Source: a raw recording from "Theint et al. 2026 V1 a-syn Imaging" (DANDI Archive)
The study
Thy1-jRGECO1a mice were injected in primary visual cortex (V1) with alpha-synuclein pre-formed fibrils, which seed aggregates in neurons, or with a control solution. They were imaged awake through a cranial window over the following months, as a model relevant to Lewy body dementia.

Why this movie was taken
It is one of many recordings collected to compare spontaneous and visually evoked activity between treatments and over time. Mouse 342 is awake and head-fixed before a black screen, 5 months after injection; the file does not say which injection it got. Two-photon imaging is in upper-layer V1, 200 µm deep. jRGECO1a brightens when neurons and their processes fire; it does not report aggregates. Left: fluorescence. Right: dF/F of the same field against each pixel's 30th percentile in this clip, black 0% to white +60%; faint flickering grain is photon noise. The clip covers 0 to 59.6 s, 150 frames, 0.4 s apart, each averaging four raw frames (10 Hz), so brief events are blurred. Pixels are 1.1 µm. Frames are rigidly aligned; depth motion and bleaching are uncorrected. The excerpt was not chosen for its content and may be uneventful.

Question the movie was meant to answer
What spontaneous activity is present in this field, where and when, and does cortical alpha-synuclein pathology affect such activity?

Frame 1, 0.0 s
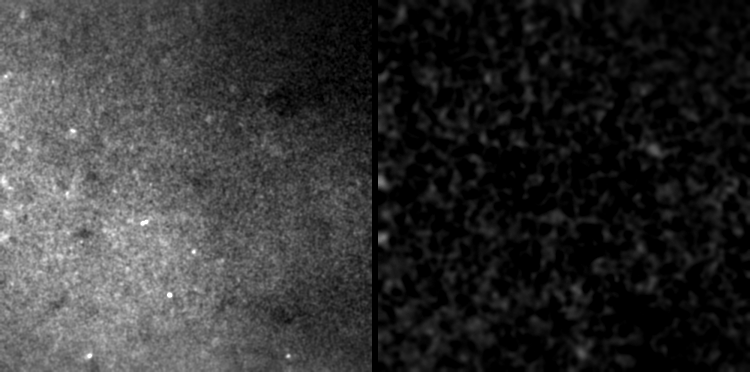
The tissue is upper-layer visual cortex, probably layer 2/3, where pyramidal neurons excite one another and receive local inhibition, thalamic drive and arousal-related input. When a Thy1-jRGECO1a neuron spikes, calcium enters through voltage-gated channels and binds the sensor, which brightens quickly. In Thy1 lines the signal then halves in about 0.1-0.2 s in anaesthetised V1 (PMC6181368), less than one frame here, so a signal lasting several frames implies continued firing. Before a black screen, activity should come mostly from ongoing network and behavioural-state signals. In other work, alpha-synuclein fibrils template misfolding of the neurons' own protein, often at presynaptic terminals, and can disturb synapses and excitability. This mouse's injection is unknown, so the clip can only describe activity, not assign it to pathology.

At this moment the population looks near its resting level: dF/F is mostly faint grain, with no synchronous rise across the neuropil. A few slightly raised spots, two at the field's edge and one on the opposite side, could be active processes or small cells, but one frame cannot separate these from noise or motion. Sensor fluorescence is mostly diffuse, as expected from densely packed dendrites and axons, and few cell bodies stand out. The compact bright puncta show no matching dF/F rise. They are probably unresponsive sensor held in lysosomes, which jRGECO1a is known to form (PMC4846379), or autofluorescent lipofuscin; they cannot be read as synuclein aggregates.

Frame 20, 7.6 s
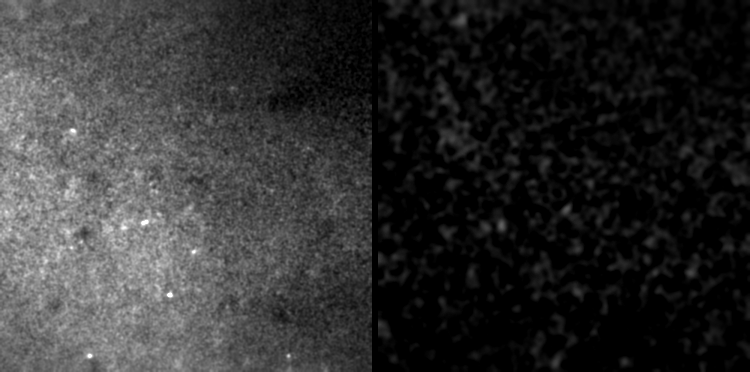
Small groups of neurons fire in brief, sparse bouts, on top of weak neuropil rises that come and go. The first rise, about 5% over the whole field, peaks at 2.0 s with two sites firing near one edge. At 2.4 s it has shrunk to another neighbourhood, where several compact, roughly cell-body-sized spots brighten together within glowing neuropil. This suggests shared local input or recurrent excitation, with spiking cells and their dendrites and axons loading calcium together. That patch is near baseline by 4.0 s. At 5.2 s one cell in the same neighbourhood and another well away from it light up. The first dims to near baseline by 6.0 s and brightens again at 6.4 s, joined by other nearby cells during a second broad rise of about 5%, so it fired in two separate bouts.

By 7.6 s almost all these signals are gone, as expected from so fast a sensor once firing stops. Membership differs between bouts, as expected when inhibition and changing input keep layer 2/3 firing sparse. Depth motion could mimic single spots, but the steady bright puncta make it a less likely cause of these separate, local rises.

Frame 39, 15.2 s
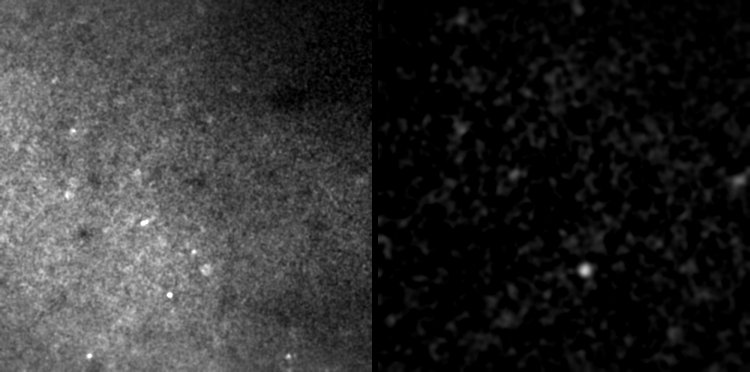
The network shows another broad, shared activation and then returns to sparse firing. Two well-separated neurons lead at 8.4 s, one of them already active around 6.4 s. At 8.8 s they dim while neuropil calcium peaks about 5% above its low level, strongest in one half of the field, and several other scattered spots brighten with it. Neuropil signal pools many dendrites and axons, so this probably reflects common input, such as a small arousal change or a wave of recurrent drive, which behavioural records would be needed to separate. The broad rise has largely gone by 9.6 s, different cells are active at 10.0 s, and the field is nearly quiet at 12.8 s.

Some neurons are re-recruited: one site active at 11.2 s returns at 13.6-14.0 s, and the stronger of the 8.4 s pair fires again at 10.4, 13.6 and 14.8 s. A third cell, weakly raised from 14.0 s, is the strongest at 15.2 s, its rounded soma about 13 µm wide now visible. Its firing probably increased over that second, because the sensor decays too fast for much signal to carry over, while its surroundings stayed near baseline.

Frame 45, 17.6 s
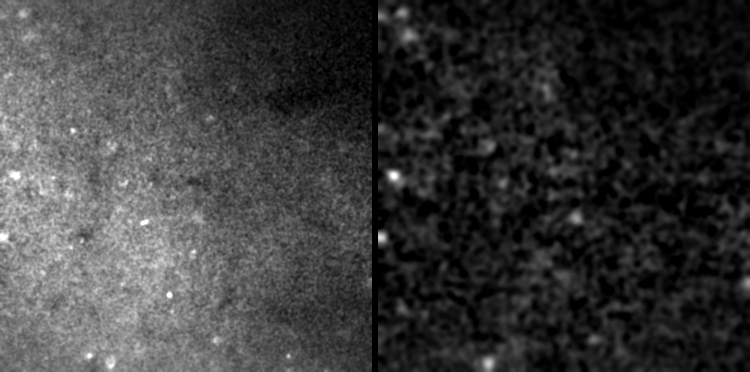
Firing passes from one small set of neurons to another, then widens into another weak, shared activation. The cell that was strongest at 15.2 s has lost nearly half its signal by 15.6 s and is near baseline by 16.0 s, when the field is nearly silent, so its spiking had tapered off rather than stopped at once.

Two well-separated neurons then rise at 16.4 s and strengthen at 16.8 s, when a third joins abruptly. The third loses more than half its signal in the next frame and is nearly gone by 17.6 s, suggesting a brief burst. One of the first pair fades over the same 0.8 s, whereas the other is still weakly raised at 17.6 s and probably kept firing. New cells near the field's edge take over at 17.2-17.6 s as neuropil calcium rises about 5% across all parts of the field. This resembles the 8.8 s event and again suggests common excitatory or arousal-related input recruiting only some cells. The static puncta hold position, so sideways motion does not explain the new cells.

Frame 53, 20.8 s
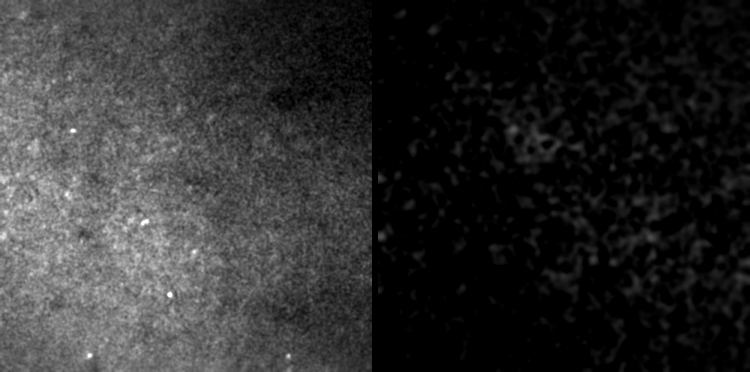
Activity settles into one local cluster, which fires in turn before the network falls quiet. The edge cells active at 17.6 s have dimmed by 18.0 s, when two close neighbours elsewhere brighten; one of them had already fired at 16.4-17.2 s. The cluster is brightest at 18.4 s: the second neighbour nearly doubles its earlier rise, a third site lights up beside it, and the neuropil immediately around them glows while the rest of the field is quiet. That confinement suggests local recurrent excitation more than field-wide drive. The strongest site is dimming at 18.8 s, and two more neighbours follow, one leading at 19.2 s and the other at 19.6 s. Nearby static puncta stay put, so these are probably separate somata or processes sharing local excitation, not one cell shifting sideways.

Away from this cluster, another cell rises at 18.8 s, is very bright at 19.2 s and is joined by a close neighbour at 19.6 s, as neuropil calcium rises weakly and broadly until 20.0 s. All are near baseline by 20.4 s, as expected once spiking stops. At 20.8 s neuropil signal is especially low on the side that had been active, probably reflecting reduced shared drive.

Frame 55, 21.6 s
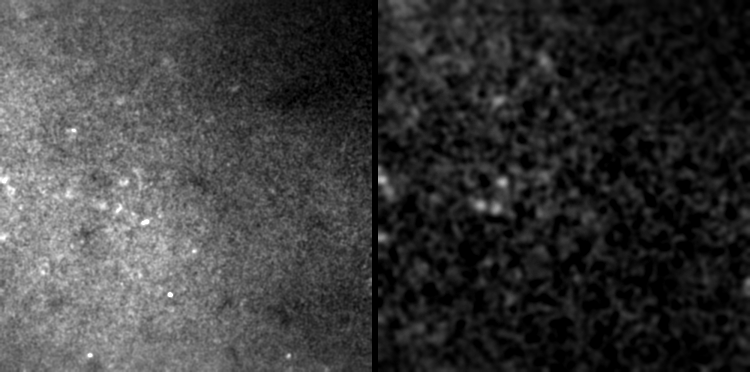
The network moves from its low point into a new bout that starts in one small group and passes to others within about 0.4 s. At 21.2 s two adjoining sites at the field's edge and a third farther along it brighten sharply together while the rest stays quiet, suggesting shared input or branches of one neuron. By 21.6 s their signal has begun to fall, and a tight trio deeper in the field has risen with a few weaker, scattered sites. The trio is not new: its members belong to the cluster that fired in turn at 18.0-19.6 s, now active in the same frame, which fits cells that share local excitation.

The trio's profiles are about 9 µm wide, near the lower end for cortical cell bodies and wide for one apical dendrite in cross-section, so off-centre somata are likelier. Dendrites cannot be excluded: a thin curved process appears beside them.

Neuropil calcium also rises about 5% broadly at 21.6 s, strongest on the side that was lowest at 20.8 s, probably as shared drive returns. The static puncta keep their places.

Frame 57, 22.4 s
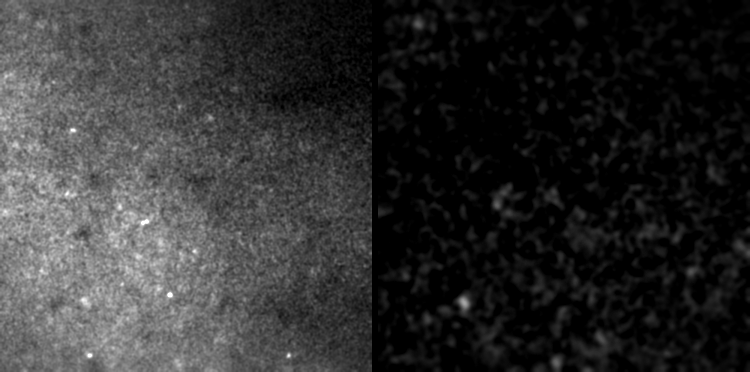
The bout breaks up quickly, and its members stop independently. By 22.0 s two of the deeper trio are near baseline, but the third stays at least as bright as before and fades to a faint patch only at 22.4 s. This neuron or dendrite probably fired again while its neighbours' calcium had already cleared. Their different time courses suggest separately driven sites rather than branches of one cell or a single motion artefact. The edge group also fades almost completely.

The broad neuropil rise is mostly lost within one frame, and by 22.4 s the side that had risen most is low again, much as at 20.8 s. A pulse of shared input shorter than a second fits this well. In Thy1-jRGECO1a mice the signal halves in 0.1-0.2 s (PMC6181368), so the sensor can follow such a fall and it need not be brain motion. The dark soma-like gaps keep about the same contrast, which also argues against a large focus change.

At 22.4 s a small site well away from the trio brightens in both fluorescence and dF/F. It had also fired at 2.8 s, so sparse firing continues elsewhere without the diffuse rise.

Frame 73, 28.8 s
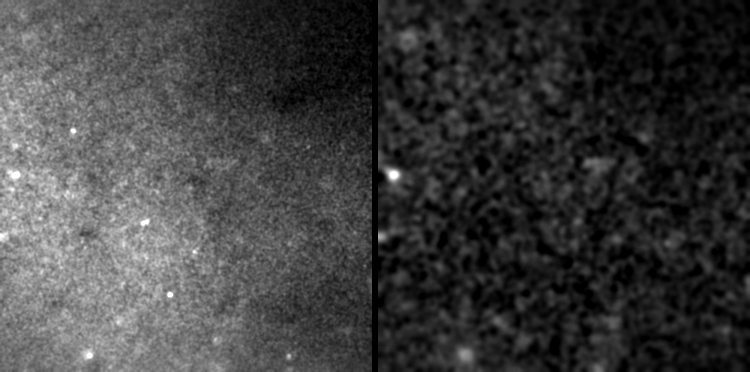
The network alternates between distributed recruitment and near-silence, and some sites return in successive bouts. Neuropil calcium rises about 5% at 23.2 s, strongest in the half of the field opposite the 21.6 s rise, with a few sites firing, so shared drive does not always favour the same territory. It is still raised at 23.6 s. By 24.4 s a different scattered set of sites is firing; the strongest is a member of the 18-22 s cluster, while the diffuse signal has lessened. Most have cleared by 25.6 s. New sites take over at 26.8 s, a site active at 24.4 s lights up again at 27.6 s, and at 28.0 s the cell that led the 8.4 s event fires strongly again. A spot at the field's edge is raised at several of these times and at 28.8 s, when a brighter neighbour joins it; that neighbour was also strong at 17.6 s. Shared input may therefore open brief windows of excitability in which a partly recurring set of neurons fires.

Neuropil rises again at 28.8 s, by about 7% and in every part of the field, the largest so far. Few strong sites accompany it, so much of it probably comes from pooled axons and dendrites.

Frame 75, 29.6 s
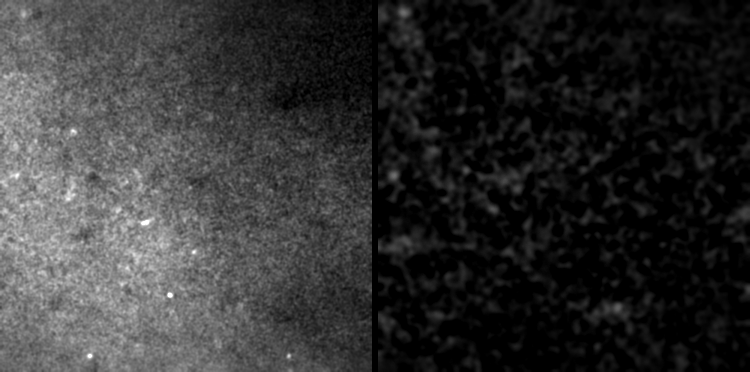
The bout passes to a new set of sites and then ends. The edge site that was strongest at 28.8 s dims slightly at 29.2 s and has lost half its signal by 29.6 s, slower than the sensor's own decay, so its firing probably tapered off. As it declines at 29.2 s, several small, separate sites on the same side of the field brighten, and one weakly raised at 28.8 s strengthens, suggesting that shared drive recruited neurons or dendrites at slightly different times. One new site lies near a static punctum yet is distinct from it in fluorescence, which supports a nearby active process rather than the punctum itself, at least here.

By 29.6 s nearly all have faded and neuropil calcium has dropped in steps over 0.8 s, from about 7% to 5% to near its low level. This graded loss across the field fits shared excitation waning, and the static puncta hold position throughout.

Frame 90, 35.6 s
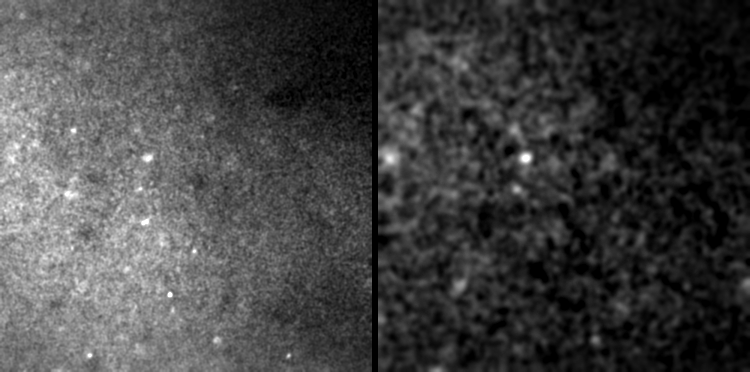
One neuron or dendrite switches from the brief bursts seen so far to sustained or repeated firing, while the surrounding network keeps changing. A site just below it is already raised at 30.0-30.8 s; the main site jumps within one frame at 31.6 s, is strongest around 34.4-34.8 s and is only slightly dimmer at 35.6 s. That is over 4 s, far longer than calcium clearance after one burst, so repeated spiking is likely. The lower neighbour stays weakly raised. One above joins by 32.8 s and becomes the brightest of the three at 34.8 s, a peak lasting about one frame, so the three vary separately. Another cell on the same side of the field is raised from 33.2 to 34.4 s.

Neuropil calcium falls to a low at 32.0 s, when the main site dips and recovers, and stays low until 34.0 s, so this site does not depend on field-wide drive. At 35.6 s neuropil jumps almost 9% in one frame across the field, its largest rise so far, and an edge site lights up, yet the main site hardly changes.

The main site is about 11 µm wide, roughly twice a static punctum, and was nearly invisible against its surroundings before 31.6 s, while the dark soma-like gaps keep a steady contrast. A deposit drifting into focus is therefore a poor explanation.

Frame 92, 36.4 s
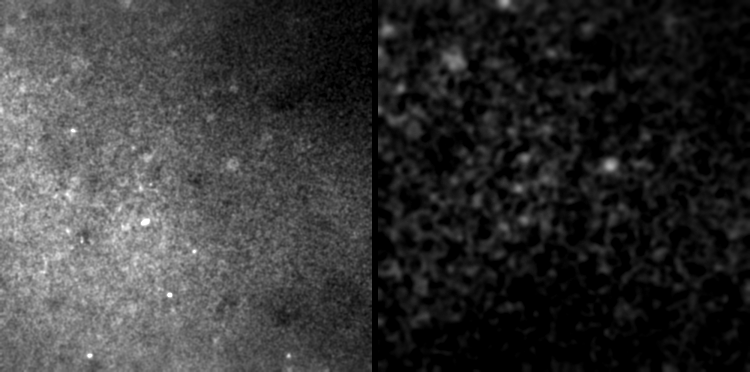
The sustained site loses its calcium signal as activity passes to other neurons. Its dF/F falls by nearly half between 35.6 and 36.0 s and keeps falling through 36.4 s, while its weaker lower neighbour persists, so the two are probably driven separately. The sensor can fall faster than this, so firing probably slowed over about a second rather than stopping at once. The static puncta hold position and the dark soma-like gaps keep their contrast as the site fades, so it went dark without a change of focus, as firing that ends would.

Away from it, another neuron, faint at 35.6 s, becomes very bright at 36.0 s and by 36.4 s is dimmer but recognisable as a rounded, soma-sized profile about 11 µm wide. Its remaining signal suggests that it still fires at a lower rate. A second soma-sized patch, faint at 35.6 s, stays raised throughout, and an edge site persists from 36.0 s. With these, eight strong sites are active at 36.0 s, the most in any frame so far. The edge site active at 35.6 s has mostly gone.

Neuropil calcium declines stepwise from its peak, most completely in the half of the field away from these cells, suggesting that shared drive is waning.

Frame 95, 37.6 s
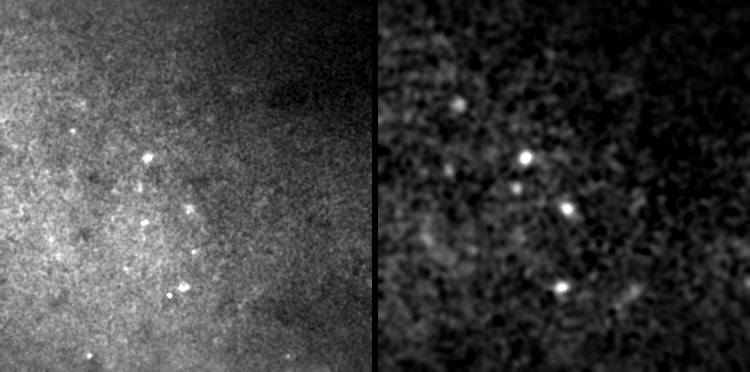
The sustained site fires again as a new bout builds. At 36.8 s it has sunk almost to baseline and neuropil calcium is low over much of the field. The rounded cell that fired at 36.0 s is still clearly raised and has lost half of that by 37.2 s; with so fast a sensor, more than a second of signal means it went on spiking. An edge site, strongest at 36.8 s, outlasts it and is nearly gone by 37.6 s.

The former sustained site and its lower neighbour rise together at 37.2 s. By 37.6 s the former has regained its earlier full strength while the neighbour rises less, so they share some input but are driven to different degrees. Return to the same place at the same strength, after a pause of about a second, supports a neuron or dendrite with recurrent firing and weakens the deposit explanation further. Two more distant sites appear strongly in that same frame, with weaker ones elsewhere, suggesting shared input that recruits selected members.

One strong site sits beside a static punctum but is clearly separate from it, which supports an active structure. Neuropil rises to about 7%, most on the side that was low, as expected if a common drive is returning.

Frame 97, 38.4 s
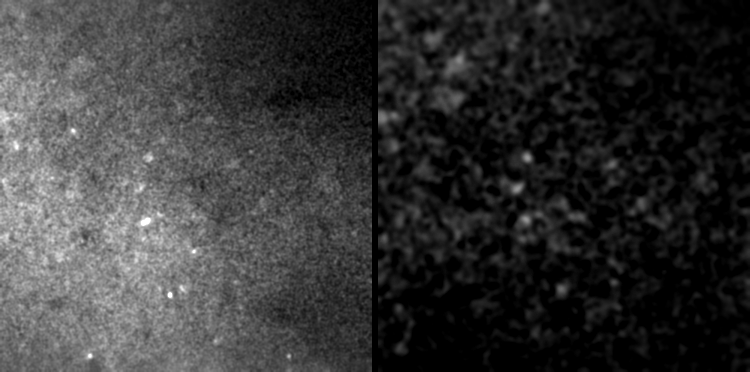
Shared drive peaks and then collapses, and the sites it accompanied stop at different times. At 38.0 s neuropil calcium reaches almost 9% above its low level, matching the 35.6 s peak, while fewer strong sites remain than at 37.6 s. So the pooled axons and dendrites peak just after the brightest local firing. One of the two distant strong sites has already lost nearly half its signal, as after a short burst. The other stays at full strength, so it probably kept spiking, and the returning sustained site dims only modestly. Its lower neighbour falls at 38.0 s and holds at 38.4 s, again on its own time course.

By 38.4 s the remaining strong sites have lost half or more of their signal and neuropil calcium has dropped by more than half, leaving a few weakly raised, soma-sized patches toward one corner. The persistent distant site falls by about two thirds in 0.4 s. In Thy1 lines the sensor halves in 0.1-0.2 s (PMC6181368), so a stop in firing is enough to explain this. The static puncta and dark gaps do not change consistently with the fall, so it probably reflects loss of excitation.

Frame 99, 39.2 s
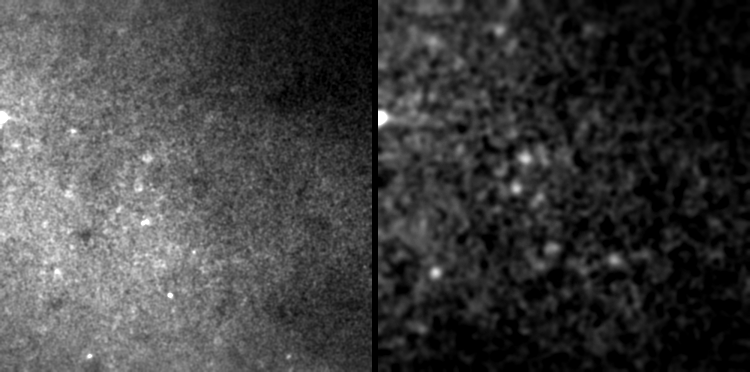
A neuron at the field's edge fires strongly as a new bout recruits smaller sites elsewhere. The edge neuron was only weakly raised at 38.4 s, brightens sharply at 38.8 s and covers more of its visible outline at 39.2 s, standing out in fluorescence too. That climb fits intensifying spiking, and it far exceeds the field's other changes, so motion alone is an unlikely cause.

The former sustained site and its lower neighbour strengthen once more at 38.8 s, the third bout for this pair since 31.6 s, but now the lower one leads. By 39.2 s it has dimmed slightly while the upper rises a little, suggesting shared input with separate drive. Two other sites, active at 38.8 s, are gone by 39.2 s, when a new one lights up between them and a distant weak one strengthens.

Neuropil calcium rises mainly on the edge neuron's side, by about 13% there against 3-7% elsewhere at 39.2 s. So territorial a rise, with the static puncta in place, suggests shared regional input more than a change of focus, which should affect the whole field.

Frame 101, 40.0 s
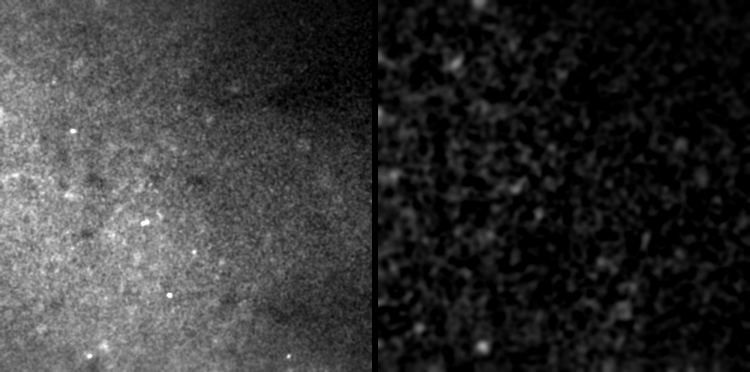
The bout winds down in two steps, with shared drive falling before the edge neuron's calcium signal. By 39.6 s neuropil calcium has dropped on that neuron's side and three scattered sites are near baseline, yet the edge neuron still exceeds the display's +60% ceiling, only slightly smaller. It probably fired longest and did not depend on the surrounding drive at that moment. Of the pair deeper in the field, the upper, which had held at 39.2 s, now fades first while the lower persists, a reversal that strengthens the case for separate drive.

By 40.0 s the edge neuron has lost most of its signal but is not quite at baseline. A fall this large in 0.4 s is within the range of jRGECO1a in Thy1 lines, whose signal halves in 0.1-0.2 s (PMC6181368), so an abrupt stop in firing is enough to explain it. Neuropil calcium drops with it across the field, as expected when shared drive is withdrawn.

A small site faint at 39.6 s strengthens near a static punctum but separate from it, and a few others rise weakly, so sparse firing probably continues.

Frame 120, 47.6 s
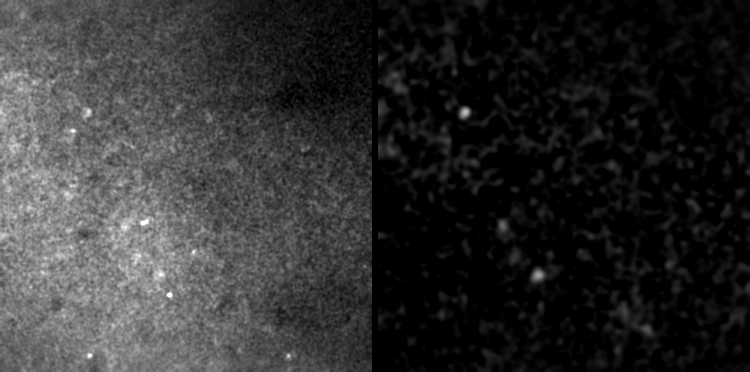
The network goes from one clustered, shared activation to a sparse regime, broken by a brief group event and one broad pulse. At 41.2 s a tight group of sites brightens within glowing neuropil while calcium rises weakly elsewhere, suggesting local recurrent excitation on top of broader drive. By 42.0 s that glow has gone.

At 42.8 s four well-separated sites fire together, one with a short process beside it. The strongest is the rounded cell that fired at 36.0 s, so it is re-recruited, and another of the four also fired at 37.6 s. Most are gone by 43.6 s, but the rounded cell stays raised at about half its peak until 44.4 s in low neuropil, so it probably kept firing on input specific to it. A site near the former cluster is raised at 42.4 s and weakly again at 45.2 and 46.4 s, consistent with re-recruitment.

At 47.2 s neuropil calcium rises 3-7% in every part of the field, and two well-separated sites begin to brighten. At 47.6 s the neuropil has fallen back while both sites are stronger, so the common pulse probably triggered local firing that outlasted it. Each lies near a static punctum but is distinct from it, and the puncta have not moved, so local firing is likelier than sideways motion.

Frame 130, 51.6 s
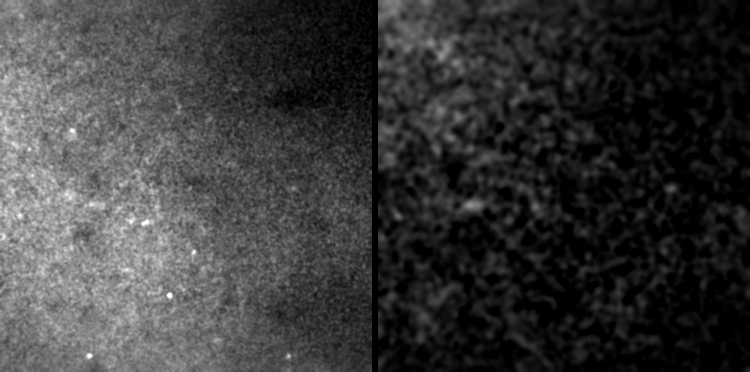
The network passes activity among separate neurons or processes, with two broader neuropil activations that differ in territory. Both sites strong at 47.6 s are near baseline by 48.4 s, when a new compact site rises. It is brighter at 48.8 s, suggesting continued spiking, but gone by 49.6 s. Another site, the cell that led the 8.4 s event, joins at 48.8 s, is still strong at 49.6 s and has cleared by 50.4 s. Around it, neuropil calcium rises 5-7% at 49.2-49.6 s in that half of the field only, so local drive probably sustains it.

Along one edge, a site active at 48.4 s returns at 50.8 s, while a neighbour raised at 49.6 s weakens and strengthens again, so this group is probably re-recruited. A rounded cell nearby also fires at 50.8 s; its brighter rim suggests a soma with sensor excluded from the nucleus.

By 51.6 s these spots have faded, but neuropil calcium rises about 10-14% in the adjoining corner, probably from pooled axonal and dendritic input too weak or asynchronous to make many local neurons fire. The static puncta hold position, and one corner rising alone is hard to explain by a shift of the whole tissue.

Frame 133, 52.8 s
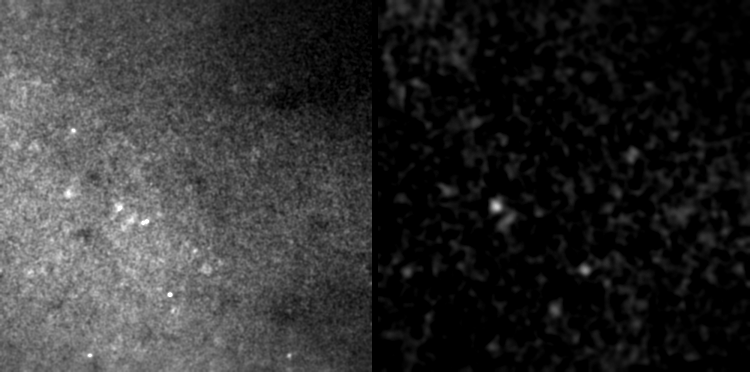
The shared activation drains away while firing concentrates in a few separate sites, so diffuse drive and local spiking part company. Neuropil calcium shrinks to the corner by 52.0 s and has nearly gone by 52.8 s. This decline over about a second is slower than the sensor's own decay in Thy1 lines (PMC6181368), so the pooled input itself probably tapered off.

Two edge sites flare at 52.0 s; one has gone by 52.4 s and the other is fading, as expected after short bursts. Deeper in the field, a site beside a static punctum rises at 52.0 s and strengthens at 52.4 s. By 52.8 s it has dimmed while an adjoining site, at most faint before, becomes the strongest. That second site led the 18.4 s cluster and outlasted its neighbours at 22.0 s, so it keeps rejoining local bouts. The punctum stays put, so sideways motion is unlikely; these are probably neighbouring neurons or dendrites with shared input but separate timing.

Two other sites appear at 52.8 s. One is the rounded soma that was the strongest cell at 15.2 s, re-recruited after long quiet.

